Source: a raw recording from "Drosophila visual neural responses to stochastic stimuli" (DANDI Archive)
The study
The authors alter ion channel expression in single cell types of the fruit fly motion-detection circuit and ask how the timing of excitatory and inhibitory inputs relates to the speed tuning of the direction-selective cells T4 (light edges) and T5 (dark edges). Mi4 is one of the inhibitory inputs to T4.

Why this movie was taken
It is one of many recordings comparing manipulated and control flies; it was not chosen for what it shows. A living female fly with RNAi against the calcium channel cacophony in Mi4 is imaged in the optic lobe by two-photon microscopy (930 nm). T4 and T5 express GCaMP6f, brighter when calcium rises. Left: fluorescence, fixed contrast. Right: dF/F against each pixel's 25th percentile in this clip, from -30.5% (black) to +266.6% (white), dim pixels damped. The clip is raw frames 1-780 of 12762, 4 averaged per frame: 195 frames, 0 to 59.69 s at the stated 13 Hz (a series header says 3 Hz, taken as an error). Smoothed by 1 px; no scale. The session used visual stimuli, but what was shown and when is not stored. Stored frames appear already motion-corrected, so black margins and jumps can occur; uniform flicker or horizontal stripes are probably stray stimulus light. No bleaching correction.

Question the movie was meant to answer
In a fly with this Mi4 manipulation, does T4 and T5 calcium change during the session, and if so where and when?

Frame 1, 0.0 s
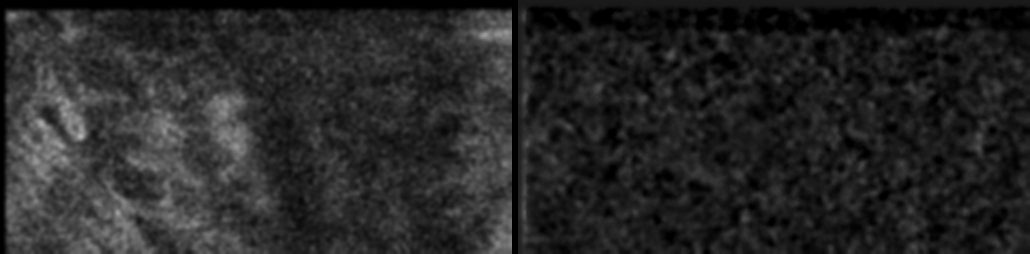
T4 and T5 are the neurons that give the fly's visual system its sense of direction. Work elsewhere shows that T4 dendrites lie in the innermost medulla and T5 dendrites in the first lobula layer, while both send axons into four lobula plate layers, one per preferred direction. A T4 cell compares neighbouring points in space: fast excitation from Mi1 and Tm3 meets slower GABAergic inhibition from Mi4 on one side of its dendrite, so the relative timing helps set which direction and speed drive it. Cacophony is a voltage-gated calcium channel that supports transmitter release. Knocking it down in Mi4 should alter the strength or timing of that inhibition; T5, which gets no major Mi4 input, is a useful internal comparison. GCaMP6f reports the resulting calcium in T4 and T5.

For now the population is near its resting calcium. Basal GCaMP fluorescence outlines patchy, probably neuropil, tissue on one side of the field, with dark gaps that could be tracheae or unlabelled cell bodies, and the neighbouring tissue is dimmer. The dF/F map holds only fine-grained noise, with no coherent patch above baseline, so no grouped T4 or T5 response is evident. The layers cannot be assigned with confidence from this frame.

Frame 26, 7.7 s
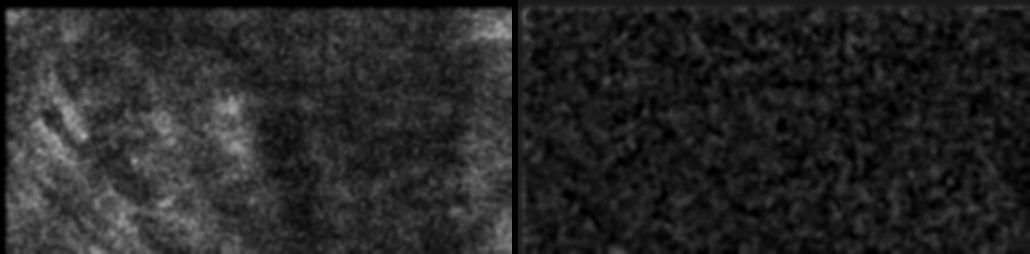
The T4 and T5 population rests for nearly all of these 7.7 s, after one brief rise at the very start. The striped neuropil gains about 16% in GCaMP6f fluorescence at 0.3 s, and the adjoining patchy neuropil about 8%; both are back at baseline by 0.9 s. Several other flies in the dataset also brighten within the first second, so the stimulus screen or the laser coming on is a likely cause, rather than something peculiar to this knockdown. From then on the dF/F grain reshuffles without building into a patch or band, even when the brain shifts slightly near 3.4 s.

This quiet fits what is known of these cells from other work: T4 and T5 have low resting activity, and their calcium rises steeply only once excitation from moving edges passes a threshold. The field-wide background is steady too, so the screen was probably unchanging. Without a suitable stimulus, weaker Mi4 inhibition would probably leave little trace, because there is little excitation for it to oppose. At least, the Mi4 knockdown has not produced obvious large-scale spontaneous activity here, though small or very brief signals in single terminals could be lost in the noise.

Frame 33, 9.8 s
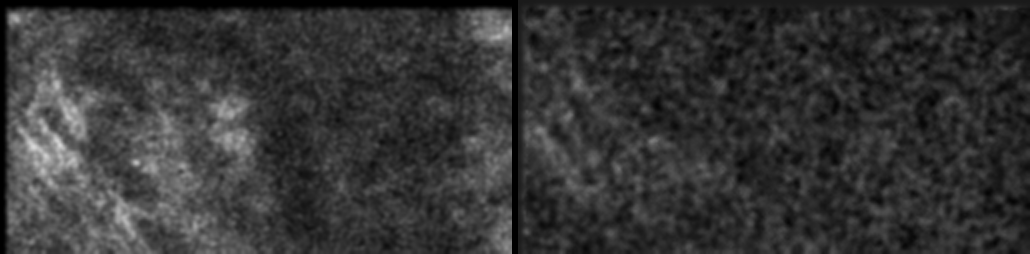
A group of T4/T5 processes now gives the first strong calcium response, centred on the striped neuropil at one edge of the field. GCaMP6f in one oblique strip starts up at 8.0 s, is about 50% above rest by 8.3 s and stays there until 9.5 s. A parallel strip and a small spot nearby join by 8.6 s. At 9.8 s the first strip is still nearly 40% up, and the patchy neuropil beside it has gained 10-20%.

A plateau of more than a second means sustained drive, not a single burst that the indicator then slowly forgets. The whole field, labelled or not, also begins to brighten evenly at about 8.6 s. That is probably stray light from a screen that is growing brighter, so a light stimulus has begun to cover it, and T4 rather than T5 would be expected to lead the response. The staggered strips could be neighbouring cells driven in turn by a moving light edge, or layers with different direction preferences. Small tissue movement is too weak to produce a rise this large. The Mi4 knockdown's contribution cannot be judged from this fly alone.

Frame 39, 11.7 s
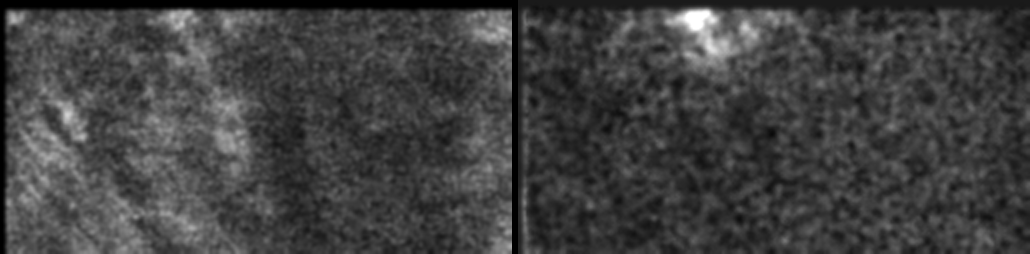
The first T4/T5 response winds down, and a separate group of processes at the upper margin switches on. Calcium in the striped neuropil falls by about half between 9.5 and 10.2 s, is still some 20% above rest at 10.5 s, and is gone by 11.4 s. At 11.4 s a faint rise appears at the upper margin, and by 11.7 s it is an intense, irregular patch more than twice its resting fluorescence, with weaker signal around it.

A different set of T4/T5 arbors has therefore been driven within about 0.3 s. The uniform background has climbed throughout this interval, as it would if a light edge were filling the screen, so the new site probably views a part of visual space the edge has only now reached. The patch is about as bright as resting neuropil in raw fluorescence and its dim baseline enlarges its dF/F. Labelled tissue sliding into place is a poor alternative, however: the resting landmarks keep their positions at 11.7 s, and small shifts of this tissue could not double its brightness. A focus change cannot be excluded from one patch alone.

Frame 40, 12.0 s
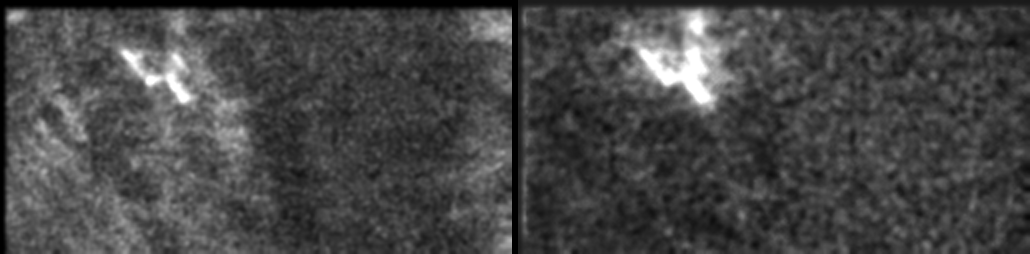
A strong calcium rise now spreads through T4/T5 processes just inward of the margin patch, reaching high levels within about 0.3 s. Two offset, roughly parallel oblique segments and a shorter branch light up as a connected zigzag, with weaker signal around them, while the original patch shrinks to a small spot. The segments reach about 2.7 times their resting fluorescence. The striped neuropil that responded first stays near baseline.

Unlike the margin patch, these segments far outshine resting neuropil in raw fluorescence, so a dim baseline cannot explain them, and the surrounding landmarks have barely moved. The sharp outlines suggest a few neurites or terminals driven strongly, rather than a whole layer. The inward progression is what a moving edge exciting neighbouring retinotopic positions in turn would produce, and the background light is still rising, as a light edge would make it. Light edges are the T4 stimulus, so T4 is the likelier source, though both cell types carry the indicator. Whether weakened Mi4 inhibition enlarged the response remains unknown.

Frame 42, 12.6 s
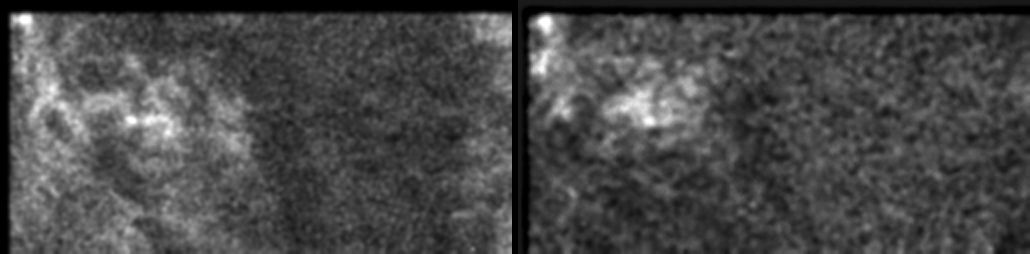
T4/T5 activity hands over from the strongly driven segments to the neuropil just inward of them. The segments peak at 12.3 s, at about three times rest, and then fall to roughly 80% above rest by 12.6 s. Meanwhile the next stretch of neuropil climbs from about 50% to 60% above rest, giving a broader, patchier signal centred slightly deeper. The striped neuropil also rises again by about 20%, and tissue at its near corner brightens briefly.

A drop by a bit more than half in 0.3 s is within the reach of GCaMP6f, so these arbors have probably just lost their drive as it moves on to their neighbours. The correction margins widen a little here, so the brain has shifted slightly. But shifts at least as large came earlier, near 3.4 s, without lighting up anything, so movement may blur the outlines without creating the signal; the corner patch, next to the margin, is the least certain part. The orderly inward handover again suits an edge crossing neighbouring retinotopic positions, and says little about Mi4 inhibition.

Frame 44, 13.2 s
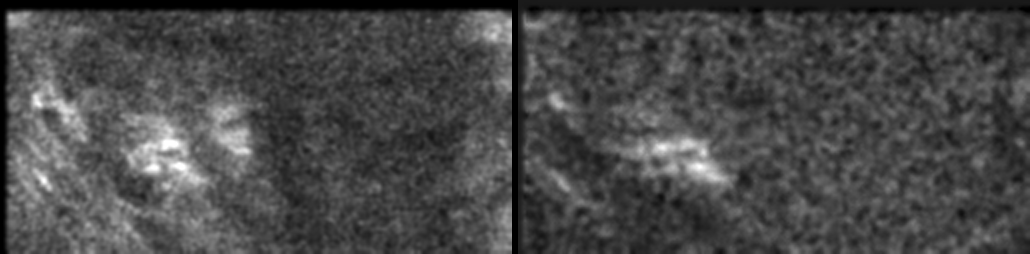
T4/T5 activity moves deeper into the neuropil and narrows. The diffuse rise of 12.6 s becomes an oblique arc at 12.9 s, when the middle stretch peaks nearly 90% above rest, then two short, roughly parallel strips just beyond it at 13.2 s, where calcium triples its gain from about 15% to 45%. The tissue behind returns to near baseline. The inner cluster joins modestly, about 25% above rest, and the striped neuropil keeps a rise of about 20%.

Neighbouring arbors excited in turn by a moving edge produce exactly this kind of sweep. Each stretch falls by about half in 0.3 s once the activity has passed, which the indicator can follow. Brain movement is a weak explanation: it would shift the whole image together, whereas here one stretch dims while the next brightens in a fixed direction. It may still sharpen or blur the outlines of the cluster and stripes. The background light is now close to its highest level, so the presumed light edge has nearly finished filling the screen. Mi4's contribution stays unresolved.

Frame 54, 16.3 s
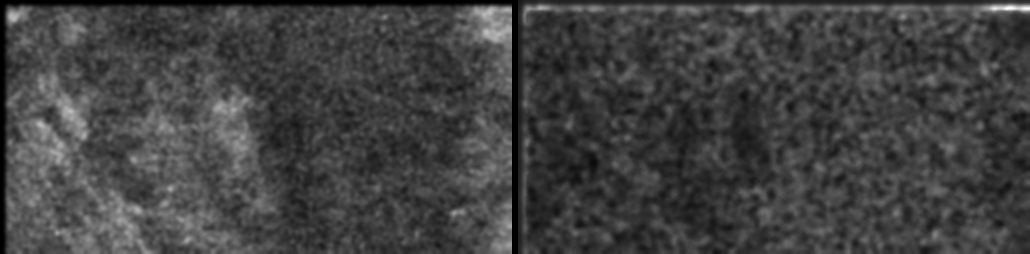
The T4/T5 response peaks in the lower neuropil, reaches the lower edge of the field and ends. At 13.5 s the two short strips have grown into an intense, jagged oblique band at about twice its resting fluorescence, one of the strongest signals of the sweep, while the inner cluster rises only about 30%. By 13.8 s the band is fading and its lower end, nearer the edge, is at its brightest. A weak remnant is left at 14.2 s, and from 14.8 to 16.3 s no coherent rise appears.

Since 11.7 s, activity has crossed the neuropil in one direction at a nearly constant pace over about 2 s. That is hard to get from tissue displacement and is what successive retinotopic positions driven by a passing edge would give. The uniform background light climbed during the crossing and has now levelled off high. Together these point to a light edge that filled the screen, the stimulus T4 is known to prefer (PMC5582866), although the stored record does not name it.

The knockdown leaves no obvious prolonged firing here, but its effect on response size or timing remains unknown.

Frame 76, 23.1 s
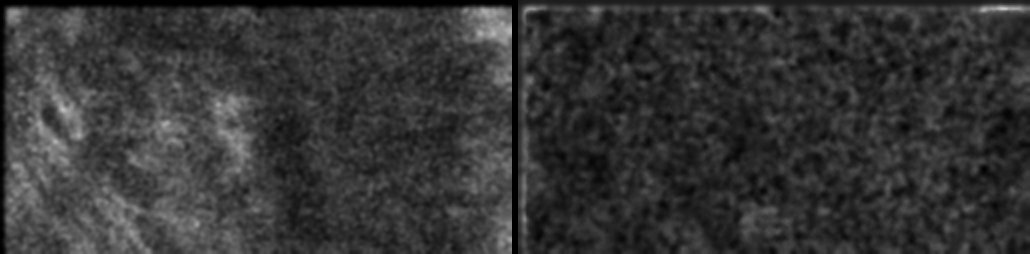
The T4/T5 population stays at rest for nearly 7 s after the sweep, with no sustained or rebound activity in the strips and bands that had responded. Through most of this time the uniform background light holds at its high level, so the screen was probably bright and still. Steady light alone therefore does not drive these cells; they wait for change. Faint curved traces at 20.9 s are gone by 21.8 s and probably reflect slight tissue displacement, as does the better-defined dark gap in the striped neuropil.

From about 21 s the background light begins to fall, and by 23.1 s it has lost about half of its rise, with no clear calcium response yet. The screen is probably starting to darken. At 23.1 s a small, weak patch stands just above the grain near the lower edge, roughly where the sweep ended. It could be the start of a new response in a few processes, but a single faint frame cannot show that.

The long silence argues against continuous spontaneous firing in this Mi4-knockdown fly.

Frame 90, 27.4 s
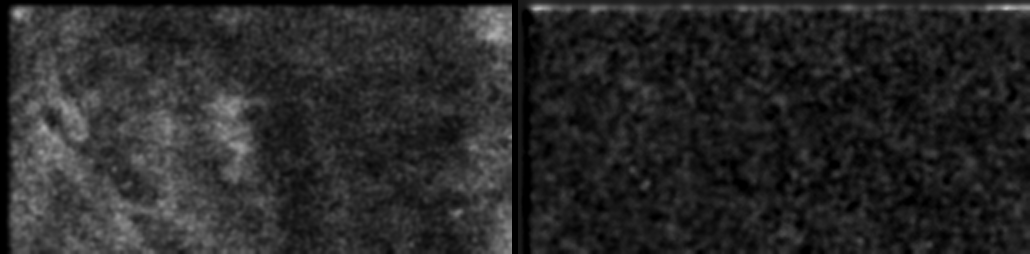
A weaker episode of T4/T5 calcium activity begins at the upper margin as the background light falls, and ends within about 3 s. By 23.7 s a broad, patchy group of processes beside the dimmer tissue, farther from the striped neuropil than the first sweep's margin patch, is about 70% above rest. It fades over the next 0.6 s and rises again modestly at 25.2 s. Small gains of 10-15% follow deeper in: near the margin at 24.0 s, in the middle neuropil at 25.2 s, and toward the lower edge at 25.8-26.2 s. By 27.4 s the population is at rest. The faint lower-edge patch of 23.1 s did not grow.

The order is the same as in the first sweep, though it is faint. A falling light level suggests a dark edge taking the same path as the earlier light edge; since T4 responds to brightening and T5 to darkening (PMC5582866), T5 probably carries more of this bout. The absence of any rise in the striped neuropil also sets it apart from the light sweep. From 24.0 to 25.2 s the brain shifts more than at any other time so far, so the weak inner signals, and with them the inward order, are tentative. Mi4's role remains untestable here.

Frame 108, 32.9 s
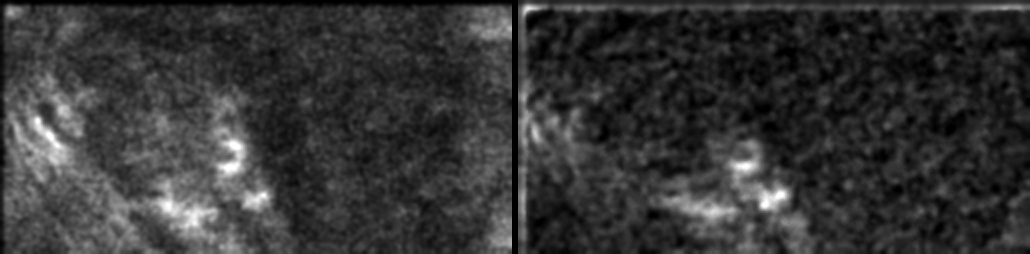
After about 5 s of rest in darkness, T4/T5 processes in the striped neuropil respond first, followed by the inner cluster and the neuropil below it. The striped neuropil starts up at 32.0 s and by 32.6-32.9 s is nearly 40% above rest, as strong as its response at 8.6 s. Sites near the lower edge stir at 32.6 s. By 32.9 s the lower end of the inner cluster forms a bright, incomplete ring, with a compact patch beside it and a longer band toward the lower edge. These far exceed resting fluorescence in both raw signal and dF/F, so calcium entry is the better reading. The dark centre of the ring may be an unlabelled profile surrounded by active terminals.

The background light begins to climb again at about 32.6 s, as it did with the first sweep, so a second light edge has probably started. The striped neuropil leads both times, although the main activity now begins near the lower edge instead of the upper margin, which suits an edge entering from another side. A slight displacement streaks the stripes in dF/F but is far too small to account for their rise. The quiet beforehand again argues against continuous firing with Mi4 knocked down.

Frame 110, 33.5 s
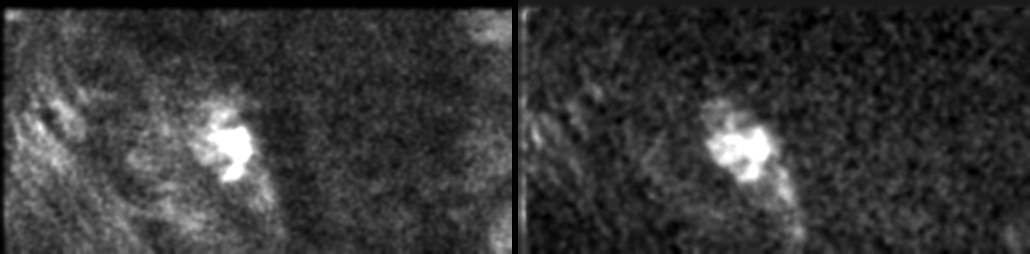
The T4/T5 response becomes concentrated in the inner cluster, where calcium climbs steeply within about 0.3 s. By 33.2 s the incomplete ring has become a compact mass that saturates much of the display in raw fluorescence and dF/F. It is still intense at 33.5 s, with weaker signal reaching toward the upper margin. Meanwhile the band near the lower edge fades almost to baseline and the compact patch beside it dims, leaving a thin tail along the tissue border. The ring's centre largely fills in, so my reading of it as an unlabelled profile now looks doubtful; it was more likely a process not yet active.

Activity therefore shifts from the lower edge toward the upper margin, against the direction of the first sweep. An edge moving the opposite way could recruit arbors in this order, but so could separate groups with different delays. Slight displacement would not explain so large a rise in place. Strong local drive is clear, but whether weakened Mi4 inhibition enlarges it is not.

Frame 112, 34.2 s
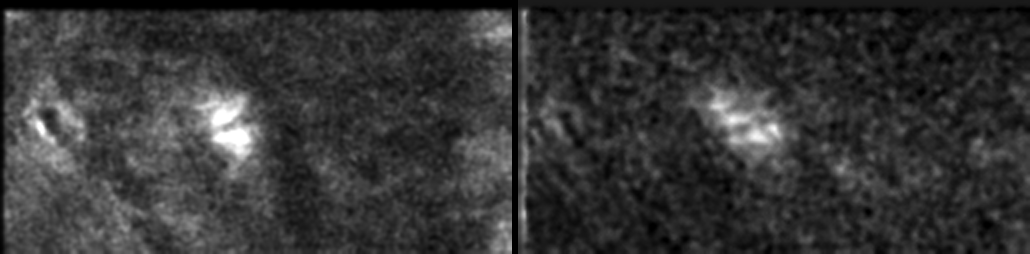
The T4/T5 response in the inner cluster passes its peak and declines over about 0.6 s, with processes nearer the lower edge shutting off first. At 33.8 s the lower half of the mass has dimmed and the tail along the border is fading, while the upper half still saturates dF/F and a small spot brightens on its upper side. By 34.2 s the tail is gone and the cluster has split into a few oblique strips of moderate dF/F, probably separate terminals or neurites that had merged at peak.

Early sites fading while later ones persist supports drive moving toward the upper margin, as an edge opposite to the first sweep could produce. The background light has risen since 32.6 s, which again points to a light edge, and so to T4. This stray light accounts for most of the even lift in the dimmer neighbouring tissue, although a weak patch in its lower part, moving the same way as the sweep, could be real calcium. The dark gap in the striped neuropil sharpens with little dF/F, so a small focus shift may also reshape the cluster. Activity shows no obvious sustained plateau despite the Mi4 knockdown.

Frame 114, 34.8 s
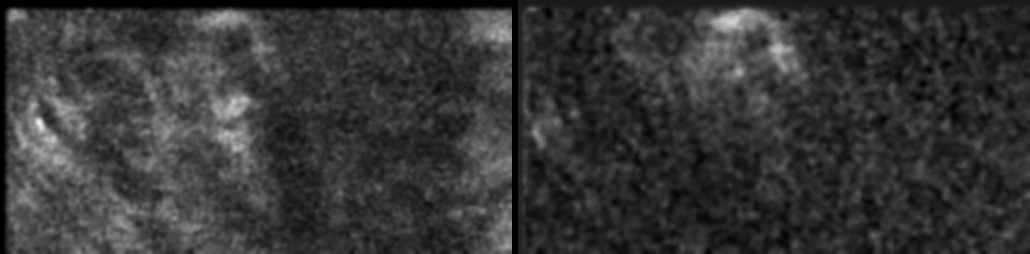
The T4/T5 response reaches the upper margin as the inner cluster returns close to rest. At 34.5 s the strong strips have given way to a weaker, diffuse band stretching toward that margin, with a small separate spot nearby. By 34.8 s calcium is highest in an arc at the margin and a short branch beside it. The cluster's two patches remain visible in raw fluorescence but with little dF/F, so they are mostly basal GCaMP6f.

Activity has thus crossed from the lower edge to the upper margin in about 2 s, roughly the reverse of the first sweep and at similar pace. That strengthens the case for an edge moving the opposite way. The inner cluster was driven far harder this time, perhaps because it belongs to T4/T5 subtypes preferring this direction. The narrowing gap in the striped neuropil and a shifting correction margin suggest some displacement, and the arc's dim baseline inflates its dF/F. Mi4's contribution remains unknown.

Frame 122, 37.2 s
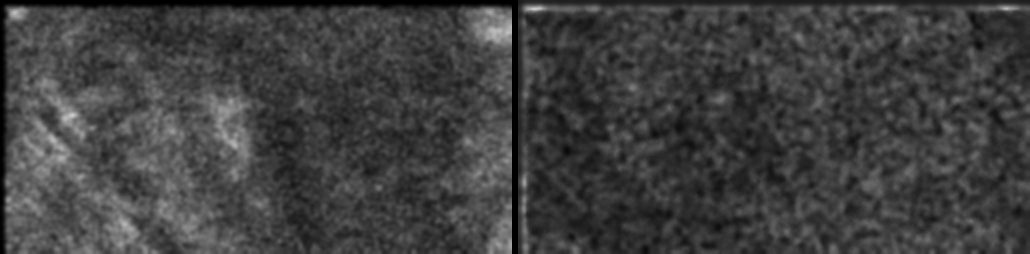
The T4/T5 response ends at the upper margin, and the whole population returns to resting calcium. At 35.1 s the arc has dimmed while the short branch beside it is still bright. By 35.7 s the branch is only a faint trace, and nothing coherent rises above the grain through 37.2 s. The inner cluster, so strongly driven at 33.5 s, shows only basal GCaMP6f and no rebound.

From lower edge to upper margin, this episode lasted about 2.5 s, much like the opposite sweep. That fits an edge leaving the part of visual space these arbors cover. The background light keeps climbing for at least 1.5 s after these cells fall silent, so the presumed light edge is probably still crossing parts of the screen they do not view. In the first sweep it was the other way round: the light was mostly up before this neuropil became active. An edge crossing in the opposite direction would reverse that timing in just this way.

The even dF/F lift across the tissue after 36 s has no cellular outline and is this stray light, not calcium. Clearance remains prompt despite the Mi4 knockdown.

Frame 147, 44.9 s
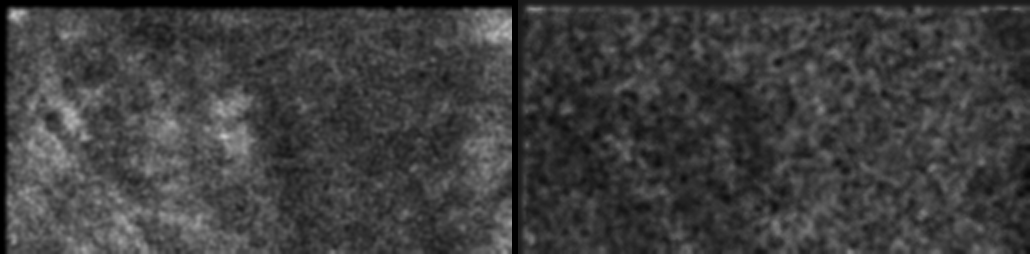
The T4/T5 population stays at resting calcium for almost 8 s after the lower-to-upper sweep. The inner cluster and striped neuropil keep their basal GCaMP6f fluorescence, and no patch in dF/F persists. The cluster's outline and the dark gap change slightly without a matching rise, so small shifts in tissue position or focus are likelier than calcium there. A sweep lasting about 2.5 s, like the earlier ones, would have stood out, though a very brief or weak response could be missed.

So the strong drive of the inner cluster left no visible afterdischarge or rebound, even with cacophony knocked down in Mi4. Quiet gaps of this length again suit cells that wait for a suitable moving edge.

At 44.9 s a faint, grainy rise appears near the lower edge, beside the border with the dimmer tissue. It could be the onset of a new response, but the similar patch at 23.1 s did not grow, so it needs to strengthen before it counts as one.

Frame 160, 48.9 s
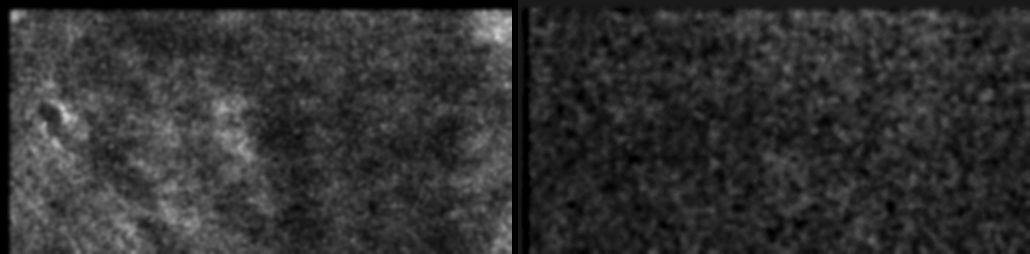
A fourth bout passes through the T4/T5 population in the same order as the 32.9 s response, from lower edge to upper margin, but during a fall in background light. By 45.5 s, processes in the tail below the inner cluster show a few compact calcium spots, nearly 50% above rest. They are just inward of the faint rise at 44.9 s, so that rise was probably a real onset. The cluster follows at 45.8 s, gaining under 30% where it gained over 120% before, and brightens again near its upper part at 46.8 s. A patch at the upper margin peaks at 47.4 s, about 80% above rest and as strong as in the earlier sweep, then moves along toward the dimmer tissue at 47.7 s. Little is left by 48.9 s.

A crossing in a little over 2 s, at about the earlier pace, suits an edge moving as at 32.9 s. The background light begins to fall at about 45.5 s, so this was probably a dark edge, and T5, the darkening-selective type, is the likelier source. The striped neuropil does not join, as it did not in the dim-going bout near 24 s. The prompt return to rest shows no prolonged firing; Mi4's effect on amplitude cannot be judged.

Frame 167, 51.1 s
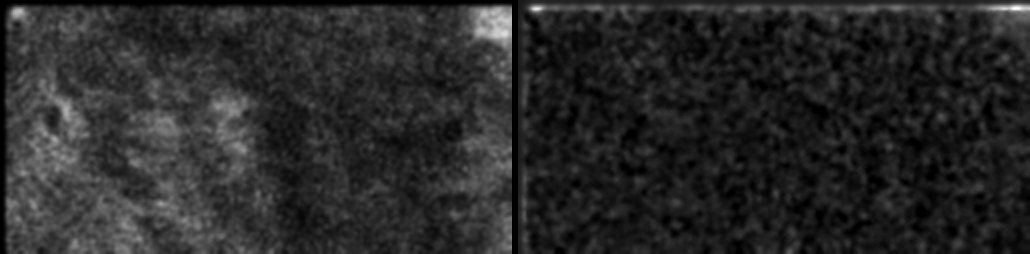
The T4/T5 population stays at rest after the dark-going sweep, with no afterdischarge in the inner cluster or the tail below it. The cluster keeps its basal GCaMP6f fluorescence while dF/F shows only shifting grain. The diffuse dF/F decline across the field has no cellular outline and matches the last of the fall in stray light, which reaches its dark level by about 50.5 s; it should not be read as calcium clearing.

A faint excess of some 15-20% lingers near the upper margin beside the dimmer tissue and fades by about 51 s. The brightly labelled tissue at the far upper corner stands out more over the same time, and a thin dF/F rim follows the upper border. These fit the brain drifting and exposing tissue where the correction margin had been, rather than calcium entry.

Four bouts have now each coincided with a change in the light and stopped when it was steady. That suits cells driven by edges better than continuous firing caused by weakened Mi4 inhibition.

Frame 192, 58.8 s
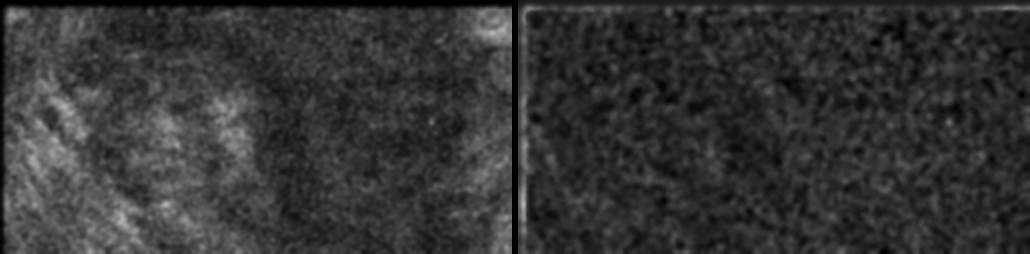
The T4/T5 population stays near resting calcium until about 57 s, while the background light is steady and dark. The inner cluster, the tail below it and the upper margin keep only basal GCaMP6f fluorescence, with no patch that lasts or travels.

At 56.9 s the striped neuropil begins to respond again. Averaged over its whole area the rise is only about 15% at 57.2-57.5 s, but the strip beside the dark gap gains nearly 25% and a small spot near it about 30%. The rise persists weakly through 58.5 s. Small tissue shifts change this region by only a few per cent, so calcium is the better reading, although the gap also changes shape. The background light starts to climb just after, at about 57.5 s, and explains the even dF/F lift across the field at 58.8 s. So a third brightening has probably begun, and the striped neuropil leads it as it led the previous two, more weakly this time.

The preceding silence again argues against continuous T4/T5 firing in this Mi4-knockdown fly. It cannot show whether inhibition is weakened, because that would be tested when motion drives the cells, against a control.

